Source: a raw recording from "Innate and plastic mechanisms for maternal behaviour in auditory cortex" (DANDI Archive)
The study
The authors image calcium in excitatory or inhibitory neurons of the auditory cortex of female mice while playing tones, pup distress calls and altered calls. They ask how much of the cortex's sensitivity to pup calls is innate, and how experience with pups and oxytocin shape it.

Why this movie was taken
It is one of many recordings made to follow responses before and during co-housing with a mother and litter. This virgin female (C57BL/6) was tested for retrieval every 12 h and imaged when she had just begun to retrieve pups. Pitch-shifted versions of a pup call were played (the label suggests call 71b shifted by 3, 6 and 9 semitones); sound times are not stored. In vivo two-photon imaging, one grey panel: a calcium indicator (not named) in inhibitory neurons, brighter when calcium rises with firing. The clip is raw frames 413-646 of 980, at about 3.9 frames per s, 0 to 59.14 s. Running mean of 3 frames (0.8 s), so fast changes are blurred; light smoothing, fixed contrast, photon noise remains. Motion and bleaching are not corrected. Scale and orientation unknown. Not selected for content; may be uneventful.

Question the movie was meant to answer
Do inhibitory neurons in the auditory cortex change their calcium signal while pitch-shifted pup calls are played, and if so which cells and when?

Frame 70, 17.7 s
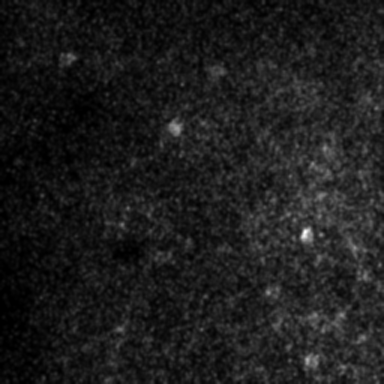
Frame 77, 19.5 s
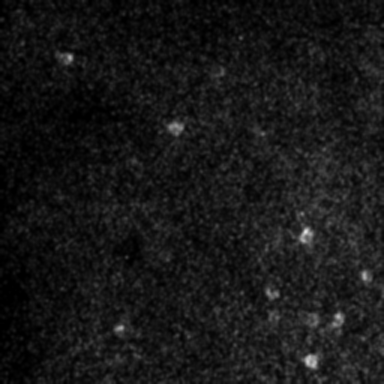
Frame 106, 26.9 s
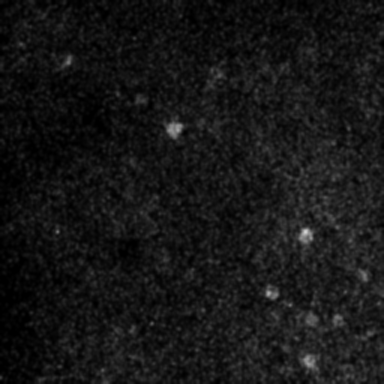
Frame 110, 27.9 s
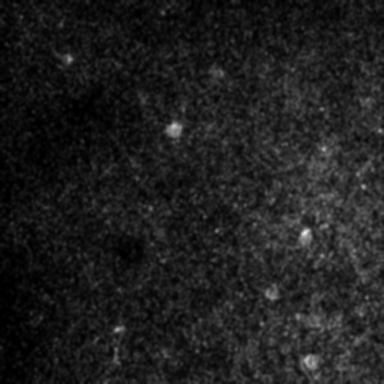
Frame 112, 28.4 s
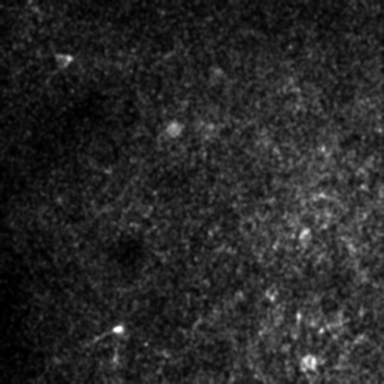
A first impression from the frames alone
Successive waves recruit different sets of inhibitory cells and branches. The wave near 28 s strongly lights the small remote body with two processes, the three-cornered soma and puncta in the cluster; the 18 s wave shares the remote body. The 38 s wave instead lights a curved neurite and the mesh above the brightest neuron, while the remote body is weak and the three-cornered soma nearly flat. The remote body and a neurite pattern near the field edge return near 49 and 59 s. Switching between sets, rather than a uniform change in strength, is what pitch-selective inhibitory responses would look like, but stimulus order is unknown and slight depth shifts could favour different neurites.

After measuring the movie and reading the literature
Call-timed waves differ mostly in strength
In a mouse's auditory cortex, inhibitory cells and their branches lit up in six waves about 10.2 seconds apart, probably one per played call; the waves differed mostly in strength, with one of the six showing some departure, and no clean switch between sets of cells was found.

The test that would decide the reader's claim, sorting waves by pitch, cannot be run: sound times are not stored and the clip holds six waves. The related test that can be run, whether different waves light different elements, came out mostly against switching.

The waves are real and regular. The five complete ones peak at the same phase of a 40-frame (10.24 s) cycle, also found in 3 of 4 other movies, loosely in one; mouse NV28 shows none. One sound per wave is a strong inference, not a recorded fact.

The reader's description is right that the 28 and 18 s waves light the remote body and three-cornered soma strongly, and that a curved neurite stands out at 38 s. But the remote body and three-cornered soma respond in 5 of 6 waves each, 38 s included, and the mesh above the brightest cell in 6 of 6. With a trace drawn on another day's movie and the same search at random places, the neurite exceeds chance in 4 of 6 waves; 38 s is only its strongest.

Strength explains most of this. One spatial pattern holds 94% of the summed squares, and remote body, three-cornered soma, bottom soma and lower mesh follow the whole-field strength order in the five complete waves. A small second pattern has p = 0.021, but p = 0.12 without the 38 s wave. So 1 of 6 waves carries it. Its repeatability within waves is weak. Two somata exceed prediction at 38 s (z 3.0 and 3.6), uncorrected among 90 comparisons.

In the same field a day earlier, neurite and remote body rose together in 3 of 3 clear waves, so they are not exclusive sets. In mouse NV33 one of five waves looked different with one baseline window but not with another; I do not count it as a repeat.

Could processing produce the impression? Yes, partly. Fixed contrast and brighter surrounding neuropil at 18 and 28 s hide a neurite that is lit there too. The 3-frame running mean blurs sound responses with slow cell events nearby. The excerpt truncates the sixth wave and leaves too few repeats. The single plane allows a brief depth shift, though lateral shift and masked structure show no jump.

What causes the strength changes (pitch, arousal, adaptation) is untested. Nearest known work opened is PMC12685297: repeats of one sound activate differing ensembles; gain-like shared variability is also known (PMC4534383). The source paper could not be read; its abstract concerns syllable interval. What is left is a small, ordinary case in one mouse.

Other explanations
1. Pitch-selective switching between sets, the reader's reading (0.1). For: waves are timed like stimuli; w4 differs most. Against: same elements respond in most waves; effect depends on w4. The needed test, sorting trials by pitch, cannot be run: no stimulus list, six trials.

2. Pitch changes the strength of a common response (cannot be separated from the best explanation; about 0.35 as cause of the strength changes). For: strength varies strongly between trials. Against: nothing measured; untested.

3. Trial state or ongoing activity adds to the w4 pattern (0.45 as cause of the small extra part). For: several cells have slow events off the cycle near 13, 22, 40, 46 s; at 40 s, just after w4, the brightest cell rises by 798 and (163,256) by 394. Against: the 13.6 s event did not visibly light the neurite. No behaviour record, so untested.

4. Noise or selection explains the extra part (0.25). For: loss of significance without w4; weak residual repeatability; uncorrected search. Against: neurite visible by eye, with a time course following the wave.

5. Depth or motion (0.1). Against: no jump in shift or masked structure. A brief axial shift within w4 is not excluded.

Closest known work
PMC12685297 (passages opened), nearest: says repeats of the same sound in auditory cortex activate differing ensembles with high trial variability. Same: trial-to-trial differences in which cells respond. Differs: tones, mostly excitatory cells. Left as new: only that here, in inhibitory cells and pup calls, the differences are mostly of strength.

PMC4534383 (passages opened): a shared multiplicative gain plus an additive offset explains cortical variability. Same: one dominant shared strength. Differs: visual cortex spiking.

PMC5830453 (passages opened): responses to natural sounds in auditory cortex are sparse and vary between neighbours. Differs: electrophysiology of activity-tagged cells.

PMC8387235 (passages opened): same group, auditory cortex photometry in co-housing; nothing on pitch maps in the passages seen.

PMC10216262 and PMC6751373 (not opened; search results): arousal or movement and inhibitory cells or coding in auditory cortex.

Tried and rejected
1. NV33 as a replicate: its third wave of five correlates 0.34 with the mean of the others (scaled-plus-noise null 1% = 0.58) with a baseline 12-7 frames before peak, but -0.25 (null median -0.15, 1% -0.54) with a baseline 20-15 frames before. The nearest baseline overlaps a slow ramp, and all 5 cells measured that rise in that wave also rise in some other waves. Claim withdrawn.
2. The neurite as exclusive to 38 s: rejected by the independent trace (4 of 6 waves above limit).
3. A mask of the upper neurite from the other movie: rises in all waves, dominated by local neuropil.
4. Upper/lower mesh ratio (2.75, 1.65, 1.34, 2.44, 1.87, 1.50): two regions with different thresholds would give it too.
5. Reading pitch order from w1-w4 similarity (0.60): untestable with six trials.
6. The first noise null (p below 0.01) ignored extra shot noise in waves; replaced by a check.
7. Affine fits to five points are weak tests; leave-one-out added.

